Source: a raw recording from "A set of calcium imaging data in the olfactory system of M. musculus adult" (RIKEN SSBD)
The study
In vivo two-photon GCaMP imaging of the adult mouse olfactory system, from sensory neurons to mitral/tufted cells, comparing activity during different nasal airflows and during odors at several dilutions.

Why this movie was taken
It is one trial of a series using guaiacol or acetophenone under periodic (artificial sniff) or continuous airflow. This one is acetophenone 1:100 with continuous airflow, both read from file labels; the odor itself may be pulsed. The signal is from mitral/tufted cells, inferred to be their dendrites in glomeruli; the GCaMP variant is not recorded. Both panels show the same 509 x 24 µm strip, 0.66 µm per pixel before 3x enlargement. Top: gray fluorescence. Bottom: blurred dF/F against the 47-52 s mean (black no change; red, yellow, white increasing rises; blue, cyan decreases). There are 207 frames, 0.106 s apart, each the mean of 3 scans, covering 47.0-68.8 s of a 76 s recording. Stimulus times are not recorded; onset near 54 s is inferred from other signals in the series, and offset is unknown. There is no motion or bleaching correction and no breathing trace. The trial was not chosen for its content and may be uneventful.

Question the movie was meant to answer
Does mitral/tufted cell fluorescence change around odor delivery under continuous airflow, and if so where, when and in which direction?

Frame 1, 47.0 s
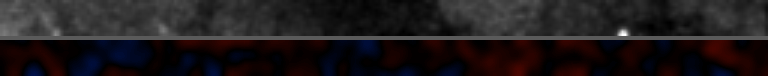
Mitral and tufted cells, the output neurons of the olfactory bulb, are at rest here, with resting calcium and no organised response. Each normally sends a primary dendrite into one glomerulus, where axons of sensory neurons sharing one odorant receptor release glutamate onto it. Spikes and synaptic input raise dendritic calcium, which GCaMP reports, while periglomerular and granule cells inhibit the output cells and can push their activity below its resting rate. In other work, sniffing paces these cells, partly because sensory neurons also respond to airflow. Continuous flow removes that imposed rhythm, so this trial asks whether acetophenone alone excites or suppresses particular glomeruli.

The GCaMP signal forms broad, moderately bright territories separated by dimmer gaps, probably dendritic tufts of several neighbouring glomeruli cut by this narrow strip, although no border is sharp enough to count them. One compact, very bright spot may be a soma or a GCaMP-filled process; its brightness alone does not mean it is active. Relative to the baseline mean, which includes this moment, fluorescence deviates only weakly, with small rises and falls intermixed and not following the territories. That fits photon noise plus perhaps some spontaneous firing, and gives the reference for any change after the inferred onset near 54 s.

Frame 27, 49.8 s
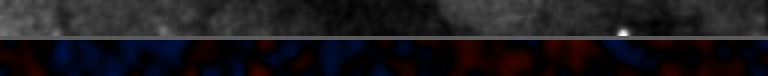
The mitral and tufted cells stay at rest, about four seconds before the inferred odor onset, and none of their presumed tufts shows a rise or fall that lasts. Small deviations from baseline do sometimes span a whole patch. The bright territory just beyond the dimmest gap swings from about 3% below its mean to 3% above within half a second, and the tuft region at the opposite end of the strip sits slightly low near 48.4 s before recovering by 48.8 s.

These swings probably include weak spontaneous activity. The two halves of most territories fluctuate together, while most separate territories do not, and the compact spot does not shift in step with them, so pulse or breathing moving the focus explains them poorly. Cells sharing one glomerulus and its receptor input should covary in this way. No 0.6 s rhythm is detectable, unlike in a periodic-airflow trial of this series. Continuous airflow alone therefore evokes no rhythmic drive here; a steady drive would be hidden in the baseline mean. An odor response would have to outlast or exceed these swings.

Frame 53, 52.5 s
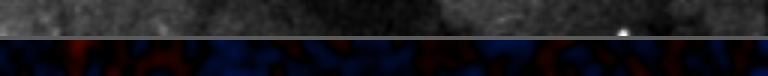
The mitral and tufted cells are still at rest, about a second and a half before the inferred odor onset. The clearest fluctuation is in the territory next to the tuft region at the far end from the bright spot. It sits slightly low from about 50.4 to 51.1 s, rises about 7% across nearly its whole width near 51.4 s, and is back near baseline by 51.7 s. The rise stops near the territory's dim margins, as it would if sister cells sharing a glomerulus were briefly co-active. The territory beyond the dimmest gap is slightly low at that peak and turns weakly positive only as it fades, so a brief spontaneous burst fits better than a shared focus shift or common noise. The rise is only slightly larger than earlier swings. The far tuft often moves opposite to this neighbor, which hints at mutual inhibition, but a repeat trial does not show that opposition.

The 52.5 s frame falls just outside the averaging window yet stays near the baseline mean, so there is no obvious bleaching or slow drift to mimic suppression later. A real response should hold one sign in the same tuft for longer than these swings.

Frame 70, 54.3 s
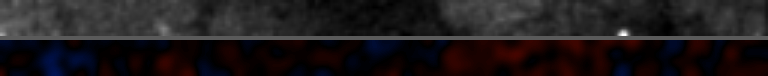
The mitral and tufted cells have reached the inferred odor onset without a clear response, though one territory is now a candidate. The bright territory just beyond the dimmest gap was mixed or slightly low at 54.0 s, turns weakly positive at 54.1 s and stays about 3 to 5% above baseline through 54.3 s, with the rise continuing toward the compact bright spot. This could be the first calcium entry as receptor axons begin to release glutamate. However, it is no larger than earlier swings, so a resting fluctuation or focus shift fits equally well; only persistence would separate them.

The tuft at the end far from the bright spot dips near 53.7 s as its neighbor sits slightly high, then reverses by 54.0 s. Opposite signs could suggest lateral inhibition between glomeruli, and the compact spot shows no matching displacement, but swings this small and brief do not establish it. The neighbor's stronger rise, about 7% near 53.0 s, fades over roughly 0.3 s and stays within its own borders, so it may be a spontaneous burst like the one near 51.4 s.

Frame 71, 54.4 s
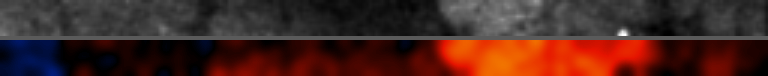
Mitral and tufted cells now respond strongly: within about 0.1 s, calcium climbs together across the bright territory beyond the dimmest gap and the dimmer tissue reaching just past the compact spot. The rise far exceeds every earlier swing, brightens the raw GCaMP signal and stops sharply at the gap, so a focus shift is now unlikely. The weak rise at 54.3 s, which I thought a focus shift could explain equally well, was probably its start.

Acetophenone arrival fits the timing, with receptor axons probably releasing glutamate onto many tufts at once. The active stretch spans roughly 140 µm and is stronger on the gap side, so it may include two adjacent glomeruli. The compact spot shows little fractional change, so its brightness probably does not reflect this response.

The gap and the territory before it rise only weakly, perhaps from scattered light or weak input. The far tuft's dip resembles earlier fluctuations and does not yet establish lateral inhibition.

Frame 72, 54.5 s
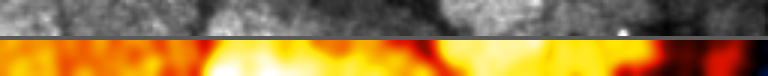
Acetophenone's drive now reaches mitral and tufted cells along most of the strip. Within about 0.1 s, the territory before the dimmest gap goes from a weak rise to the strongest fractional increase, and the far tuft and its neighbor follow with a smaller one. The raw GCaMP signal brightens too. The first responder also keeps climbing, so calcium entry still outpaces clearance.

Dim margins between territories rise less, and tissue beyond the compact spot stays near baseline apart from one weak patch. This argues against a global brightness change and suggests separate glomerular inputs. The staggered start probably reflects receptors with different sensitivities crossing threshold as odor builds up in the nose. At 1:100, even weakly tuned receptors may be recruited.

The weak rise before the gap, which I put down to scatter or weak input, was probably this response starting. The far tuft's reversal weakens the case for lateral inhibition there.

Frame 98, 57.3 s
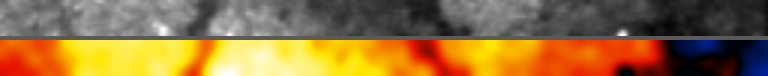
Mitral and tufted cells now follow acetophenone in a regular train of pulses rather than holding a steady response. Calcium in the first responder peaks near 54.6, 55.3, 55.9, 56.4 and 57.1 s, about 0.6 s apart, and falls only partway between peaks. The territory before the dimmest gap follows about 0.03 s later and the far tuft's neighbor about 0.08 s later. No such rhythm was detectable under airflow alone, and 0.6 s matches the artificial sniff interval of this series' periodic trials. Machine-timed odor pulses are therefore a likelier pacemaker than breathing or network inhibition, though nothing recorded here reports the valve.

The far tuft behaves differently: its fluorescence more than doubles on the first pulse, is only about 13% up by 55.2 s, then rises just 25 to 40% per pulse, peaking about 0.15 s after the first responder. Its receptor input has probably adapted, as strongly driven glomeruli do at high concentrations in other work (PMC8059884), though recruited inhibition would also fit. Beyond the compact spot, tissue rises about 20% at 54.8 s but hardly answers later pulses. The first responder and the dimmer tissue beside it share one time course, so one glomerulus or two under common input both fit.

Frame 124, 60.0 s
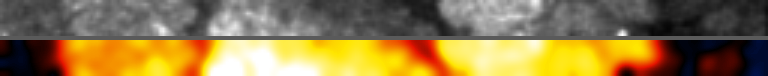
Acetophenone still drives mitral and tufted cells about every 0.6 s, and each presumed glomerulus keeps its own place in the cycle. The first responder peaks near 57.7, 58.2, 58.9 and 59.5 s and is climbing again at 60.0 s. Its far-side neighbors follow in the same order each time, and the far tuft peaks last, as the first responder is already falling. The far tuft therefore answers every pulse late, and its quiet moments are a phase lag rather than selective silence. A repeat trial gives nearly the same lags, so they belong to the glomeruli; receptor kinetics, sensitivity or local inhibition could set them. Such repeated asynchrony argues against focus motion.

The drive adapts unevenly. The first responder keeps returning to about 120% above baseline, while the peaks of the far tuft's neighbor slip from about 130 to 105% and those of the far tuft from about 40 to 30%. Between pulses the first responder falls to about 25 to 30% above baseline and the territory before the dimmest gap only to 50 to 65%, so that territory probably receives longer or stronger input. Beyond the compact spot, calcium stays within about 5% of baseline with no sustained suppression.

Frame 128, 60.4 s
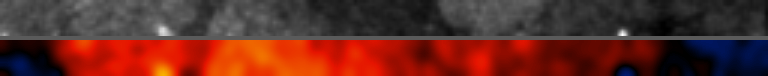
Mitral and tufted cells pass through one acetophenone-driven pulse here, and it runs as a staggered wave across glomeruli. At 60.0 s the first responder is already strong while the far tuft is near baseline. The far tuft's neighbor and the territory before the dimmest gap climb further by 60.1 s, and the far tuft peaks only at 60.2 s, at about 27% above baseline, as the first responder and the dimmer tissue beside it already decline. All have fallen steeply by 60.4 s.

The far tuft is late and brief, as on the pulses before. Its lag of about 0.15 s behind the first responder fits later arrival of receptor input: in awake mice, glutamate onset on these dendrites varies over about 127 ms between glomeruli (PMC8059884). Weaker input would delay it too, and inhibition may shorten the transient. Because calcium more than halves in about 0.2 s, the indicator is fast enough to follow a 0.6 s odor rhythm. At 60.4 s the territories are close to the bottom of their usual cycle, so this frame alone cannot tell an ordinary trough from the end of the train. Beyond the compact spot, tissue again dips only weakly.

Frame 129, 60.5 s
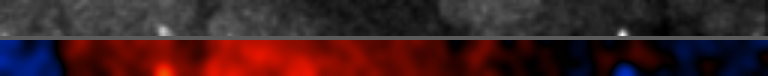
Mitral and tufted cells continue to lose calcium as this acetophenone bout ends, and the next pulse fails to arrive. The first responder was climbing steeply at this phase of the previous cycle, 0.6 s earlier, but now drops to near baseline except for a weak remnant beside the gap, and the dimmer tissue toward the compact spot is mixed. The far tuft's neighbor also weakens, while the territory before the gap remains about 20% elevated, as might be expected from its stronger response. Input has probably paused while pumps and exchangers clear calcium and GCaMP releases it.

The far tuft goes from mixed to about 10% below baseline across its width, stopping sharply at its neighbor, and its raw signal dims. Earlier troughs stopped close to baseline, so periglomerular or granule-cell inhibition, or loss of resting drive, may be involved. The fall is no faster than the decline in the other territories, where calcium roughly halves in 0.1 s, and the compact spot does not jump in position, so a sudden focus shift is less likely, although a small bright process there also dims. One frame is not yet a lasting decrease.

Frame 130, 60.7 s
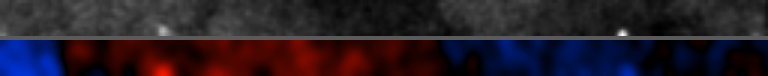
Mitral and tufted cells have nearly finished this acetophenone bout, and calcium reporting in two separate places now falls below its pre-odor level. The territory before the gap loses most of its remaining rise within about 0.1 s, leaving it and the far tuft's neighbor weakly and patchily elevated. The first responder goes from a faint remnant to slightly below baseline, as does the dimmer tissue toward the compact spot, while the far tuft sinks further.

The far tuft's deepening dip shows that its undershoot was not single-frame noise. Both low regions end sharply beside still-elevated tissue, and tissue beyond the compact spot drifts back toward baseline, so uniform dimming is unlikely. Periglomerular and granule-cell inhibition recruited by the bout, or a pause in resting receptor input, could explain this. The first responder's dip is no larger than resting swings, however, and such rapid falls may still include tissue movement, so suppression remains provisional.

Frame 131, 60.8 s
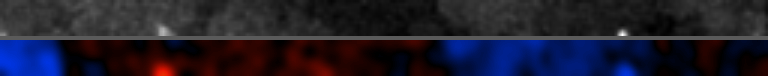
Mitral and tufted cells of the first responder now sink clearly below their pre-odor calcium level, where the last note found only a dip within the range of resting swings. The decrease deepens across nearly the whole territory, most strongly beside the dimmest gap, and continues toward the compact spot. The far tuft stays low without recovering, while its neighbor and the territory before the gap lose most of their remaining rise and settle near baseline.

The two glomerular regions that emptied first are thus the ones that undershoot, as expected if the bout recruits periglomerular and granule-cell inhibition, or if receptor input pauses and removes some resting drive. The later-emptying tufts may simply still be clearing calcium. Tissue movement could still contribute, because the small bright process in the far tuft's neighbor stays raised while the compact spot sits below baseline. Recurrence after the next bout would strengthen the case for suppression.

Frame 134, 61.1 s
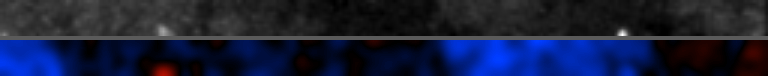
Mitral and tufted cells remain suppressed in the same two glomerular regions, and the suppression now looks sustained. Calcium in the first responder keeps falling in small steps to about 20% below baseline, deepest near the gap, and the decrease extends just past the compact spot, matching the stretch that was first excited. The far tuft has stayed low since about 60.5 s, longer than resting swings lasted.

The far tuft's neighbor and the territory before the gap settle at or barely below baseline, so lagging clearance alone explains the contrast less well. Selective inhibition or loss of resting receptor drive fits better. In other work, mitral/tufted calcium suppression nearly always accompanies reduced glutamate (PMC8059884), which favors lost drive, and the first responder follows airflow strongly in a periodic-airflow trial, so it probably has resting drive to lose. The small bright process stays raised and the compact spot low, as a slow drift of about half a micrometer could cause, but that is unlikely to dim two broad regions so evenly; a repeat trial shows the same two undershooting.

No pulse has followed the one near 60.1 s, although the 0.6 s rhythm would have placed the next peak near 60.7 s, so odor has probably ended or paused.

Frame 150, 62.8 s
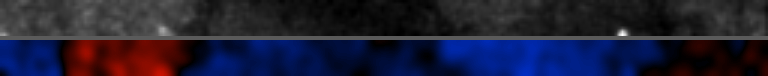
One group of mitral and tufted cells becomes active again alone while its neighbors stay suppressed. In the far tuft's neighbor, calcium hovers near baseline until 61.6 s, is above it from about 61.7 s, reaches about 16% across its width by 62.1 to 62.3 s, holds to 62.6 s and eases slightly by 62.8 s. The rise brightens the raw GCaMP signal and stops at both borders, so it probably marks one glomerulus rather than a new shared bout. A repeat acetophenone trial shows a weaker rise in the same territory at the same stage, whereas after guaiacol it sits below baseline. An odor-off response or lingering acetophenone on sensitive receptors therefore fits better than rebound after any strong drive, though the missing offset time leaves these open.

The first responder is lowest near 61.5 to 62.0 s, about 23% below baseline, and its dip becomes shallower from about 62.2 s. The far tuft also recovers only partly. About two seconds of regional decrease favors real suppression, by local inhibition or lost resting drive, over brief movement. The territory before the gap, which had settled near baseline, now holds a dip of about 7%, so suppression probably spreads more widely than I described, with differing depth and delay.

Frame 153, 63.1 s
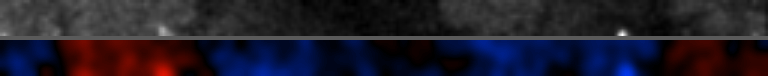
The first responder's mitral and tufted cells are slowly regaining resting calcium, consistent with inhibition easing or resting receptor drive returning. Their dip shrinks unevenly from about 14 to 8% over 0.3 s, most clearly beside the dimmest gap, where both excitation and suppression had been strongest, and the gap itself is back near baseline. This gradual return contrasts with the abrupt start of an odor pulse, so it is probably recovery rather than a new response.

The far tuft's neighbor stays elevated within the same borders, with little further change. Its activity has now lasted about a second, which suits continued drive or prolonged rebound better than one brief burst. The far tuft fluctuates slightly below rest, and the territory before the gap keeps its weak dip, so recovery is not uniform.

The compact spot has stayed about 15% below baseline since the pulses ended and does not follow its surroundings as they recover. Slow displacement of a small, bright structure at the strip's edge explains that better than inhibition. Tissue beyond it rises only weakly, within earlier swings.

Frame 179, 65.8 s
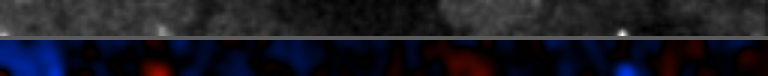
Most mitral and tufted cells return toward resting calcium, but the far tuft stays suppressed. The first responder loses its dip by 64.0 s and then sits weakly above baseline, first beside the gap and at 65.4 s out into the dimmer tissue, before shrinking back by 65.8 s. Inhibition has probably eased or resting receptor drive returned; the small overshoot is within resting swings, so it is not a new odor bout. The territory before the gap keeps only a faint, patchy dip.

The far tuft's neighbor stays active through 64.5 s, falls near baseline at 64.9 s, returns at 65.4 s and lapses again. This suits intermittent input, such as lingering acetophenone, better than the single prolonged rebound I considered.

The far tuft deepens from 64.9 s and remains low whether its neighbor is active or quiet, so inhibition directly tracking that neighbor is unlikely. Lasting local inhibition or lost receptor drive fits better, though its small bright processes vary and the compact spot stays low, so slow tissue displacement could contribute.

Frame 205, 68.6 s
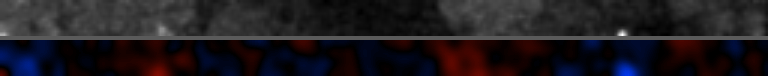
The mitral and tufted cells mostly settle near rest, while one glomerular group keeps reactivating about eight seconds after the last shared bout. The far tuft's neighbor rises about 13% across its width near 66.3 s, falls to baseline by 66.6 s, rises as much again near 67.1 s and less near 67.6 s, and is at baseline by 67.9 s, stopping each time at its border with the territory before the gap. These swings exceed its resting ones but are irregular and do not keep the 0.6 s odor rhythm. Intermittent drive, perhaps residual acetophenone on sensitive receptors, or spontaneous bursting fits better than a single rebound.

The far tuft's dip is shallower at 66.3 s, when its neighbor is strongly active, deepens by 66.6 s as the neighbor falls quiet, and only partly recovers, which further weakens inhibition by that neighbor. The territory before the gap loses its weak dip by 68.2 s.

The first responder stays about 5% above baseline for most of this time, longer than resting swings. The tissue has held nearly the same position since about 62 s and a repeat trial ends similarly, so slightly raised resting activity is more likely than slow drift.

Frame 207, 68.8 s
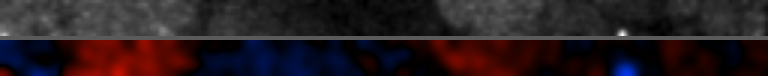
The far tuft's neighbor is activating again as the movie ends: its mitral and tufted cells go from a faint, mixed signal to a rise of about 12% across the territory within about 0.2 s. The raw GCaMP signal brightens, and the rise stops at the border with the territory before the gap, which is weakly below baseline. This quick onset suits a synchronous burst or phasic receptor input better than slow drift or rebound. The small bright process there becomes less distinct, so slight movement may contribute.

The first responder's weak rise spreads across its width at the same moment, but it remains within its recent swings, and after the odor the two territories show no consistent shared fluctuation. The far tuft stays partly low.

Overall, acetophenone probably excited several glomeruli under continuous airflow from about 54.4 s, in ten pulses about 0.6 s apart with fixed lags between territories, followed by region-specific decreases and intermittent reactivation of one glomerulus. The steady interval, absent before the odor and repeated in other trials, points to machine-timed odor pulses rather than breathing, but without stimulus times this is inferred. Inhibition and lost receptor drive cannot be separated.

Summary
Mitral and tufted cells collect glutamatergic input from receptor axons in glomeruli, while periglomerular and granule cells restrain them; GCaMP reports the resulting dendritic calcium. From 47.0 to about 54.0 s the cells rested, with weak fluctuations that mostly stayed inside single territories and are probably partly spontaneous activity. At 54.4 s calcium rose abruptly in the territory beyond the dimmest gap, and by 54.5 s most of the strip had joined. Activity then came as ten regular pulses, about 0.6 s apart, until about 60.4 s. The first responder led each pulse, the territory before the gap followed by about 0.03 s, the far tuft's neighbor by 0.08 s and the far tuft by 0.16 s. The far tuft more than doubled on the first pulse but rose only 25 to 40% on later ones. When the next pulse failed to come, near 60.5 s, the far tuft fell below baseline, followed by the first responder, which reached about 23% below and recovered by 64.0 s. Inhibition or lost resting receptor drive probably explains this. The far tuft stayed mostly low. Its neighbor reactivated alone from about 61.7 s and intermittently until 68.8 s. Regions with sharp borders and separate time courses are probably different glomeruli.

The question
The movie answers mostly yes. Fluorescence clearly changes close to the inferred odor onset. Increases begin at 54.4 s in the territory beyond the dimmest gap, spread along most of the strip by 54.5 s, and repeat every 0.6 s to about 60.4 s. Tissue beyond the compact spot rises about 20% on the first pulse and hardly afterwards. Decreases follow: by 61.1 s the far tuft and first responder are nearly 20% below baseline, while the far tuft's neighbor is near baseline and later rises. A repeat trial shows the same rises, lags and decreases. Attribution to acetophenone is probable, not proven, because stimulus times and a blank trial are missing. Tissue drifts laterally by only about half a micrometer, which can explain the lasting dimming of the compact spot but hardly the broad decreases.

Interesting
1. Activity pulsed every 0.6 s despite continuous airflow, with no such rhythm before the odor. The interval equals the artificial sniff period of this series and recurs in two other continuous-airflow trials, so pulsed odor delivery is the likeliest source. I am confident of the rhythm, less of its source. Recording valve timing, nasal pressure and breathing, with constant odor and blank trials, would test this.

2. Territories kept fixed lags of up to 0.16 s, nearly identical in a repeat trial, so odor timing across glomeruli survives without sniffing. In other work, glutamate onset on these dendrites varies by about 127 ms between glomeruli (PMC8059884), so receptor input could set the order, with local inhibition as an alternative. Confidence in the lags is high. Trials across dilutions, with receptor-axon imaging, would separate the causes.

3. After the pulses, one presumed glomerulus reactivated while its neighbors stayed low. It did so in the repeat but not after guaiacol, which suits lingering odor or an odor-off response better than general rebound. The undershoots may reflect lost receptor drive, since mitral/tufted suppression usually accompanies reduced glutamate (PMC8059884). I am fairly confident of the contrast, less of its cause. Known offset times, blanks, and glutamate imaging with local GABA-receptor block would help.

